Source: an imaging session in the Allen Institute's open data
# A motor cortex neuron that won the reward but fell silent before it came

One neuron in the motor cortex of a thirsty mouse was given control of a water spout. The brighter the cell's calcium signal, the faster the spout slid towards the mouth. Such a neuron usually becomes more active within minutes. This one did the opposite. Its bursts decided which trials were won, yet by the second half of the session it burst less than half as often as it had in a short recording before the task.

The neighbouring cells suggest a reason. The neuron belonged to a tight group that existed before the first trial. Two cells fired just ahead of the group. Others rose with it and stayed active as the spout came close, and by then the group had gone quiet. The burst that won a trial typically came four and a half seconds before the water. That this gap prevented learning is a guess. The order of firing and the gap are measurements, from one session in one mouse.

## The circuit and the task

Layer 2/3 of motor cortex is a recurrent network that receives sensory and frontal input and drives the output neurons of layer 5. A brain–computer interface lets the experimenter decide which of its cells matters. In published work with this task, the chosen or "conditioned" neuron roughly doubled its activity within 40 trials, and most of the spout's travel came in the last second before reward (Daie and colleagues, 2026, bioRxiv preprint, PMC12991118).

Here, 23 hand-picked cells were imaged 150 µm deep in the primary motor cortex of a 14-week-old male, 58 times a second. Their cell types are unknown, and each signal includes some glow from the surrounding tissue. The mouse carried a Cas9 transgene, but no gene editing is recorded. Imaging covered 103 seconds without a task, called rest below, and then 119 complete trials in 24 minutes.

A tone opened each trial. The conditioned cell had 10 seconds to move the spout 7 mm, which counted as a hit, and a lick then released water. After a pause of about 3 seconds the spout withdrew and the next tone sounded. From trial 14 onwards, the same activity moved the spout a third more slowly. The mouse's training history is not given, but it seemed to know the routine: its tongue met the spout before the end of travel on 69 of 76 rewarded trials.

Activity is given as the percentage rise of fluorescence above a cell's baseline. A burst is a rise of at least 40% in the conditioned cell. The typical burst reached 71% and lasted 0.7 seconds at half height.

## 1. Bursts decided the trial, long before the water

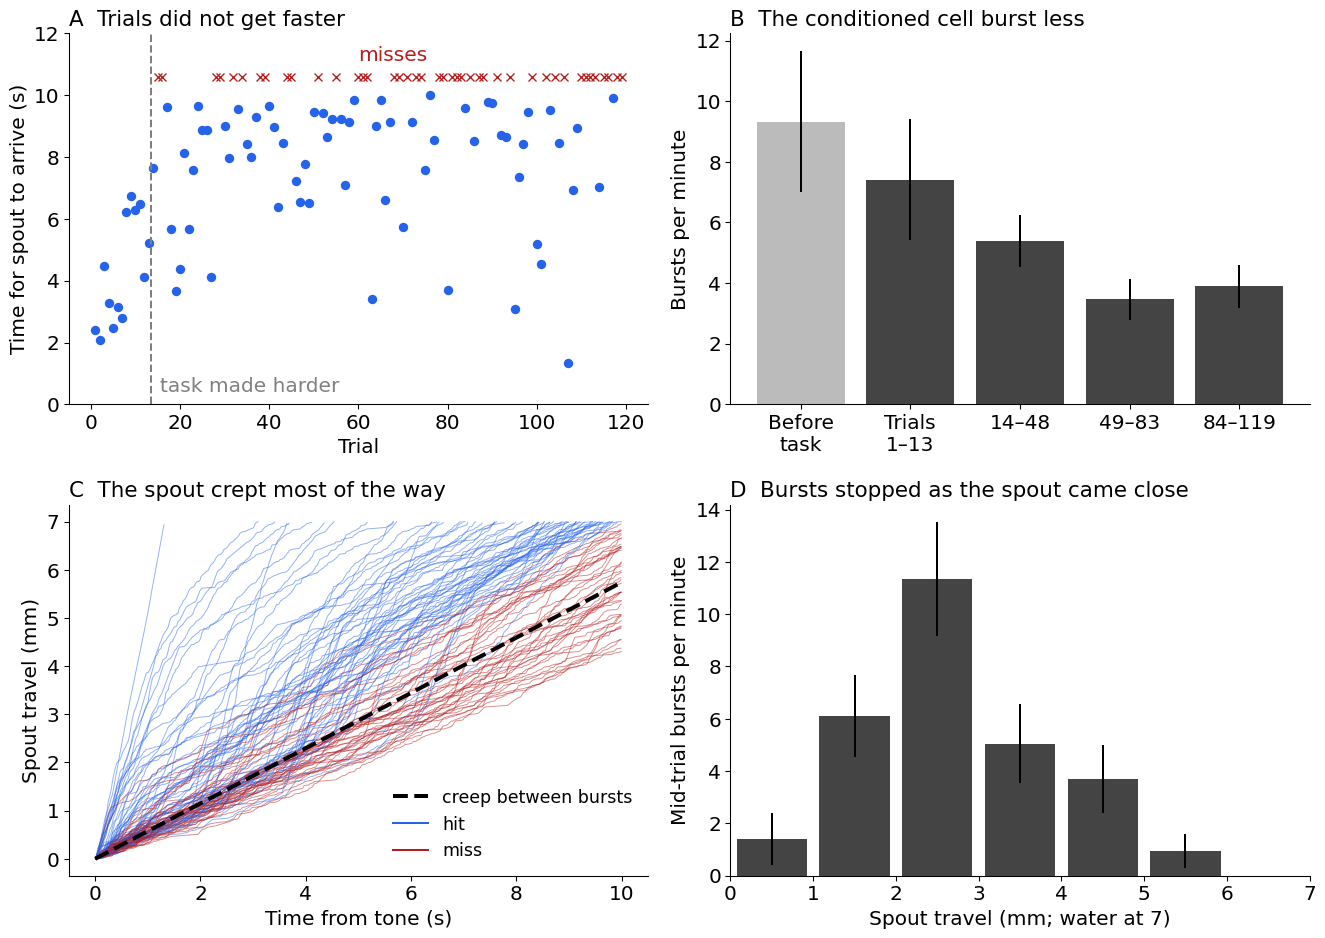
The conditioned cell did not have to move the spout the whole way. The threshold for movement lay just below its resting brightness, so the spout crept forward at 0.57 mm per second between bursts (panel C). Baseline fluorescence and measurement noise alone would give 0.49 mm per second. This creep accounted for about three quarters of all travel at the harder setting, and it would leave the spout just over 1 mm short when time ran out.

A typical burst added 1.6 mm, just enough to close that gap. At the harder setting, 61 of 79 trials with a burst were hits, against 3 of 27 without one.

But the cell burst at a particular stage of the approach (panel D). It gave 11 bursts per minute while the spout was 2 to 3 mm along its track, and 0.5 per minute over the last 2 mm. This was not simply recovery from an earlier burst, since the contrast held when the cell had been quiet for at least 3 seconds. Only two of its 109 bursts began in the pauses after trials.

As a result, the last burst of a rewarded trial began a median of 4.5 seconds before the water, and never less than 1.6 seconds before (60 trials at the harder setting). The final second carried only a tenth of the travel. Probably the cell is tied to a phase of behaviour that ends when the spout draws near, and the creep finished the job.

## 2. The conditioned cell grew quieter

The cell burst 9.3 times per minute at rest and 7.4 times per minute in the first 13 trials, all of which were hits. Over three successive blocks at the harder setting it gave 5.4, 3.5 and 3.9 bursts per minute, and the hit rate went from 71% to 57% to 53% (panels A and B). Both declines were modest trends (each p ≈ 0.02 to 0.03), but neither measure showed a sustained rise.

The step from 7.4 to 5.4 reflects longer trials. The cell gave about one burst per trial on both sides of the change, and 0.8 to 0.9 in the last two blocks. Its bursts also shrank, from a typical 86% in the first harder block to 61% in the last. Its baseline brightness stayed within about 3%, so bleaching is an unlikely cause. The mouse kept licking and collected 76 of the 77 rewards it earned.

The cell's resting activity would have done better than its working activity. Played through the harder rule, the resting trace wins about 85% of trials, even after matching baselines. The real figure was 60%. The rest period was short, however, and the cell may have been picked because it was lively then.

The cell's timing did help. Its task activity, replayed in place, wins 58% of trials. Slid to random times, it wins 47% (95% range 40 to 53%). Over half of this advantage arose simply because the cell was quiet in the pauses, when a burst would have been wasted.

In other experiments, motor cortex neurons activated a quarter of a second before reward became more active, and those activated after reward became less so (reviewed by Hira, 2024, Neurophotonics, PMC10876015). The same review puts the window for dopamine-dependent strengthening of cortical inputs to the striatum at about one second. Every burst in those 60 trials began outside such a window. But the review also notes that learning from reward usually tolerates delays of a few seconds, and here a burst gave immediate feedback by speeding the spout. Waning thirst or arousal could also explain the decline, and this session cannot separate the possibilities.

## 3. The cell came with two partners

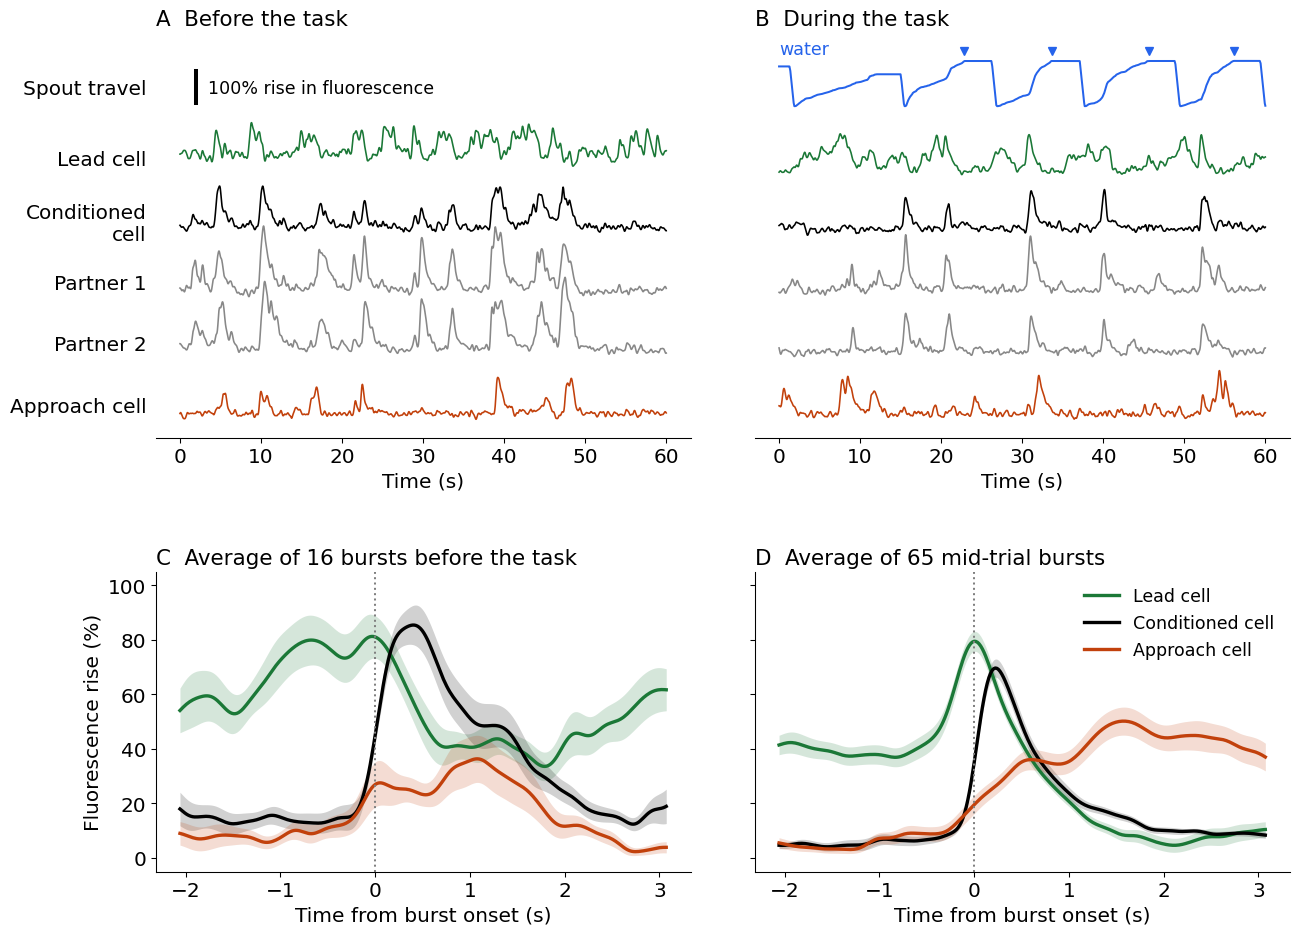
Two other cells fired almost in unison with the conditioned cell before it had earned anything (panel A). At rest, their correlations with it were 0.90 and 0.87, where the median pair of cells had 0.27. During the task the partners joined 88% and 69% of its bursts, against about 22% and 14% expected by chance.

Overlapping outlines do not explain this, because the three signals shared no frame-to-frame noise. Nor does a glow common to the whole field: with the average of the other 20 cells removed, both resting correlations were still 0.84. Mid-trial bursts began while the brain was nearly still. The partners also fired alone, with 25% and 12% of their large events finding the conditioned cell nearly silent. They are most likely separate neurons, though without images, branches of one neuron cannot be fully excluded.

Reward did not tighten the group. The correlations were 0.79 and 0.77 in the first third of the task and 0.65 and 0.67 in the last, a fall that may partly reflect fewer and smaller bursts. Shared input or mutual excitation probably binds these cells. In effect, the spout was connected to an existing ensemble.

## 4. Two cells led the group, and others outlasted it

Two further cells, the lead cells, rose about 0.25 seconds ahead of the conditioned cell during mid-trial bursts (panel D shows one). They were already falling when it peaked. At least one of them was strongly active at the start of 85% of these 65 bursts, against 31% of random moments. They were not a sufficient trigger, since only about 30% of their own events were followed by a burst.

The burst was part of a wider event: 16 of the 20 cells outside the group brightened with it, typically by 13 percentage points. Afterwards, the more active lead cell dropped well below its earlier level. Other cells, called approach cells here, went on climbing and stayed high for seconds. The two clearest peaked on average 1.6 and 2 to 2.5 seconds after the burst began.

Some of this handover passes through the apparatus, because a burst brings the spout closer. But at matched spout positions, those two approach cells were still 11 to 12 points higher after a burst, and the lead cell was 12 points lower.

Only the first part of this order appeared in the 16 bursts at rest (panel C). There the lead cell was active beforehand and then fell by 24 points. The approach cells rose by 20 and 12, but they rose and faded with the conditioned cell, lagging it by 0.2 seconds at most, against about 1.4 seconds in the task. Their late, sustained activity belonged to the task.

The chain was not obligatory. Bursts at the very start of a trial were followed by little approach activity, and approach cells still came on in trials with no burst. A plausible guess is that the sequence accompanies a movement, such as a shift of posture that takes the mouse from waiting to being ready to drink. The brain lay about 1 µm from its usual place around a mid-trial burst, and 2.7 µm from it one to three seconds later. Movement-related activity is known to be widespread in the mouse brain and especially strong in motor regions (Nature Neuroscience, 2025, PMC12779545). Order in time does not show that these cells excite one another.

## 5. The neighbours followed the spout's distance more than the clock

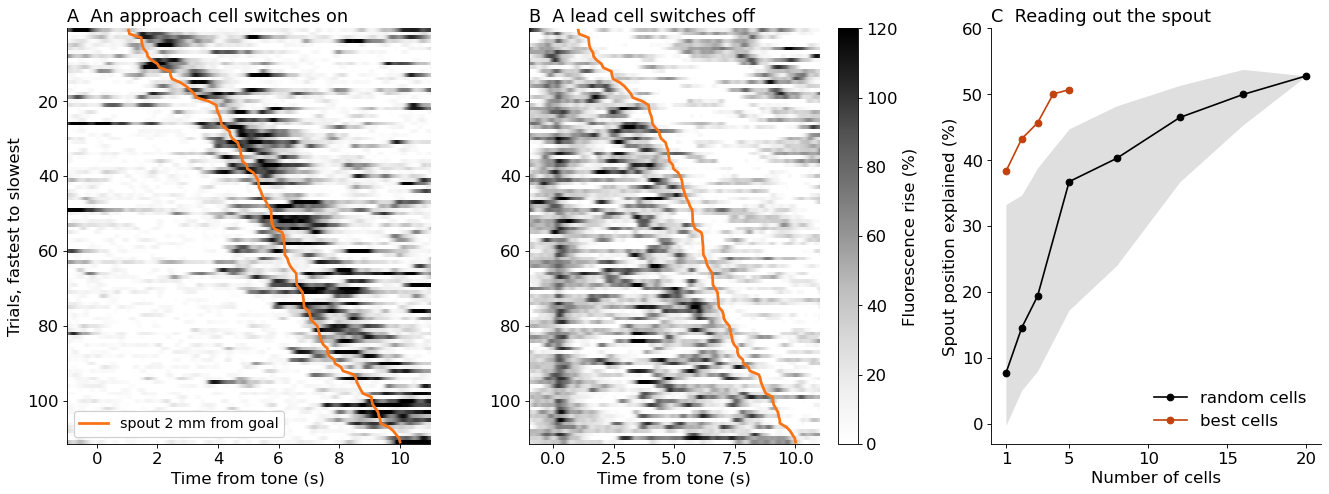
The spout took anywhere from 1 to 10 seconds to come within 2 mm of its goal, which separates distance from elapsed time. The clearest approach cell switched on around that point whenever it came, and the more active lead cell switched off (panels A and B).

Of the 20 cells outside the conditioned group, 13 were predicted better by spout position than by time since the tone, on held-out trials and before any lick was detected. Eleven peaked in the last 1.5 mm, though only four rose by 20 points or more, and the weaker ones may mainly reflect the surrounding glow. The other two were the lead cells, which preferred the middle of the track. For the three strongest cells, position explained 28 to 34% of the variation in activity, and time explained 7 to 10%.

A few cells carried most of this information (panel C). The best single cell explained 38% of the variation in spout position, the best four 50%, and all 20 together 53%, with a typical error of 0.7 mm. About 16 randomly chosen cells were needed to match the best four. Time-shifted activity explained nothing. A clock alone explained 46%, but clock and cells together reached 71%. The conditioned cell, whose activity set the spout's speed, explained only 2% of its position.

These cells need not be measuring distance. The brain shifted by a few micrometres as the mouse got ready to lick, and that shift predicted the clearest approach cell nearly as well as position did (31% against 34%). A simple optical artefact is unlikely: with the brain in its usual place, the cell still rose from 4% with the spout far to 45% with it near. Even so, only five of the 13 cells kept a clear position signal once brain motion, time and recent bursts were all allowed for. The likeliest account is that the nearing spout, perhaps felt by the whiskers, prompts mouth and body movements that these cells help prepare or report.

## 6. The departing spout started the next trial's activity

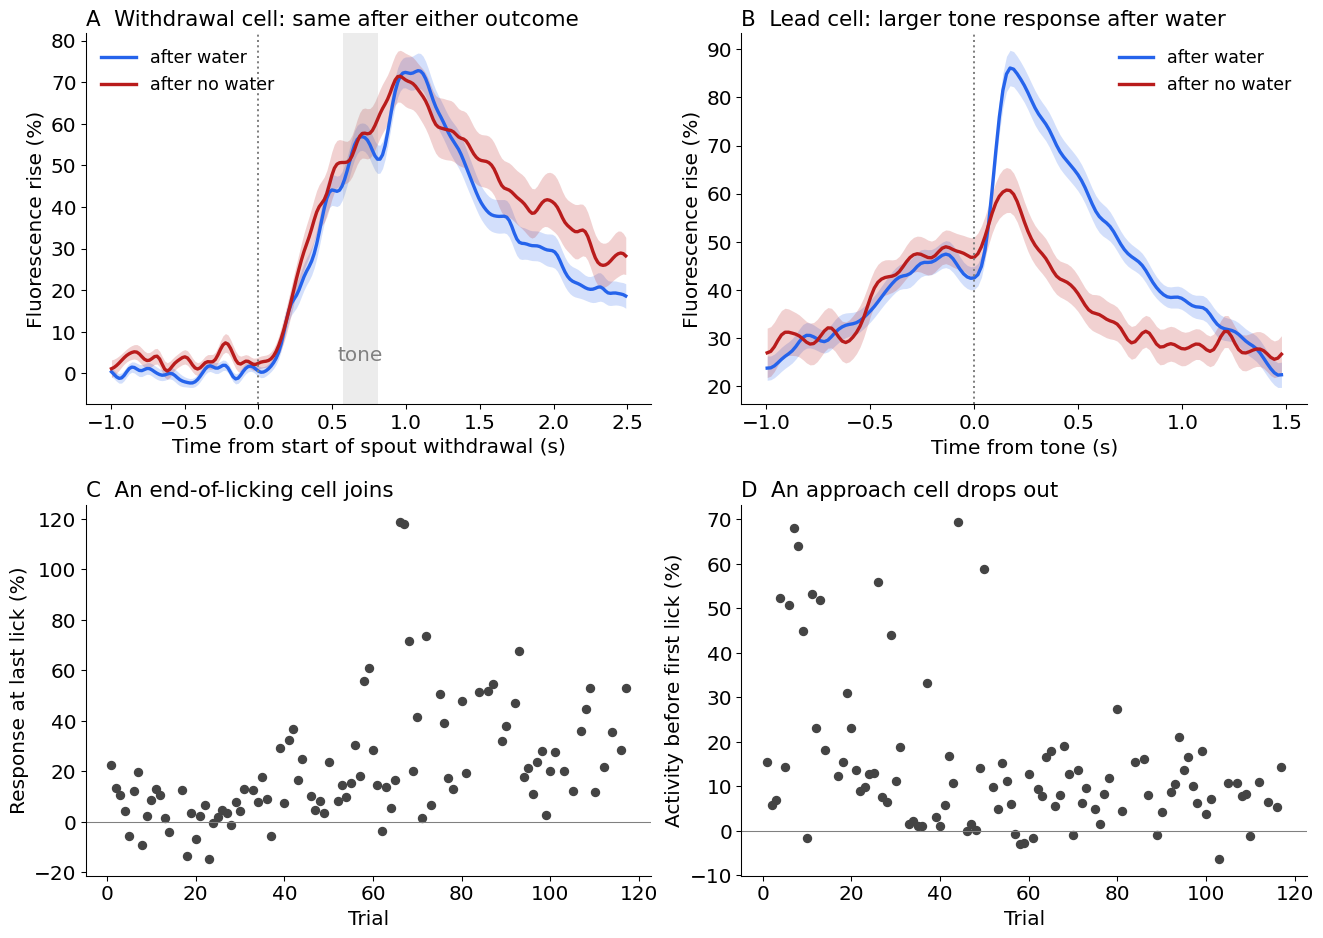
The circuit did not wait for the tone. One cell responded to 92% of spout withdrawals, starting about 0.2 seconds after the spout began to move and peaking at 73% (panel A). The tone came only 0.6 to 0.8 seconds after withdrawal began. Eight cells, including the conditioned cell, had risen reliably before it sounded.

This moment was the conditioned cell's other favoured time. The 1.5 seconds after withdrawal began made up 12% of the session but held 41 of its 109 bursts, and 15 of those began before the tone. Such a burst gave the next trial a head start. At the harder setting, 25 of 29 trials that began with one were hits, against 38 of 76 others.

This useful response weakened early. The conditioned cell burst on 10 of the first 12 withdrawals and on 31 of the next 107, with no further downward trend. The sound or touch of the moving spout, or the mouse's reaction to it, probably supplies the drive. The drop could be habituation, but it also coincided with the switch to the harder setting.

## 7. The lead cells carried a trace of the last reward

The withdrawal cell responded equally whether or not the mouse had just drunk. The lead cells did not. Both responded sharply at the tone, which closely followed the spout's stop, reaching half height in about 0.1 seconds. The response was much larger after a rewarded trial (panel B). One rose by 34 percentage points after water and 6 after none. The other rose by 42 and 11 (63 and 43 trials, both p < 0.00001). One further cell showed a smaller effect in the same direction.

The difference survived allowance for time in the session, for activity before the tone and for the tone's slightly later arrival after a hit. Licking alone did not produce it: after trials in which the mouse licked but got nothing, the two responses were only 13 and 11 points.

The effect did not reach the conditioned cell, whose tone response was 8 points after water and 11 after none. The next trial was a hit 62% and 57% of the time respectively.

The circuit was already in a different state before the tone. Late in the pause, eight cells were more active after no water, including the clearest approach cell (28% against 11%), as if the mouse were still poised to drink. A reward may leave the mouse in a posture or state of attention that makes the lead cells more responsive some four seconds later. This need not be a memory of the outcome as such. After a hit the spout also withdrew from closer in, and the task first required the conditioned cell to be quiet.

## 8. Most cells kept their place, while a few joined or left

Each cell's profile across the trial was largely stable. The median correlation between early and late rewarded trials was 0.84, close to the 0.88 between alternate trials, and 18 of 23 cells exceeded 0.7.

The strength of participation changed more. A cell that fired as licking ended responded on 6 of 49 lick bouts before trial 56 and on 33 of 49 from then on (panel C), although the number of licks per reward barely changed. One approach cell faded from 35% in the first 13 trials to 9% in the last block, mostly soon after the task became harder (panel D). One lead cell gave 15 events per minute at rest, almost none in the first 13 trials, and 8 to 10 per minute afterwards. Focus drift is an unlikely cause. Estimated depth was steady, and both cells that joined had been plainly active at rest.

These few striking cases give no support to a simple rule in which activity just before water is strengthened. The end-of-licking cell that joined fired after the water, and the cell that faded fired before it. A change in how the mouse moved, or in its thirst, would fit at least as well.

## What this session suggests

In this patch of cortex, the conditioned neuron already had partners, and cells that fired ahead of it. In the task it burst early in the approach, and the creeping spout let an early burst be enough. The circuit earned water on most trials without the cell bursting in the second before reward. If the delay is what held learning back, raising the movement threshold above the baseline and its noise, so that only a burst could finish a trial, should reverse the decline. That prediction remains untested.

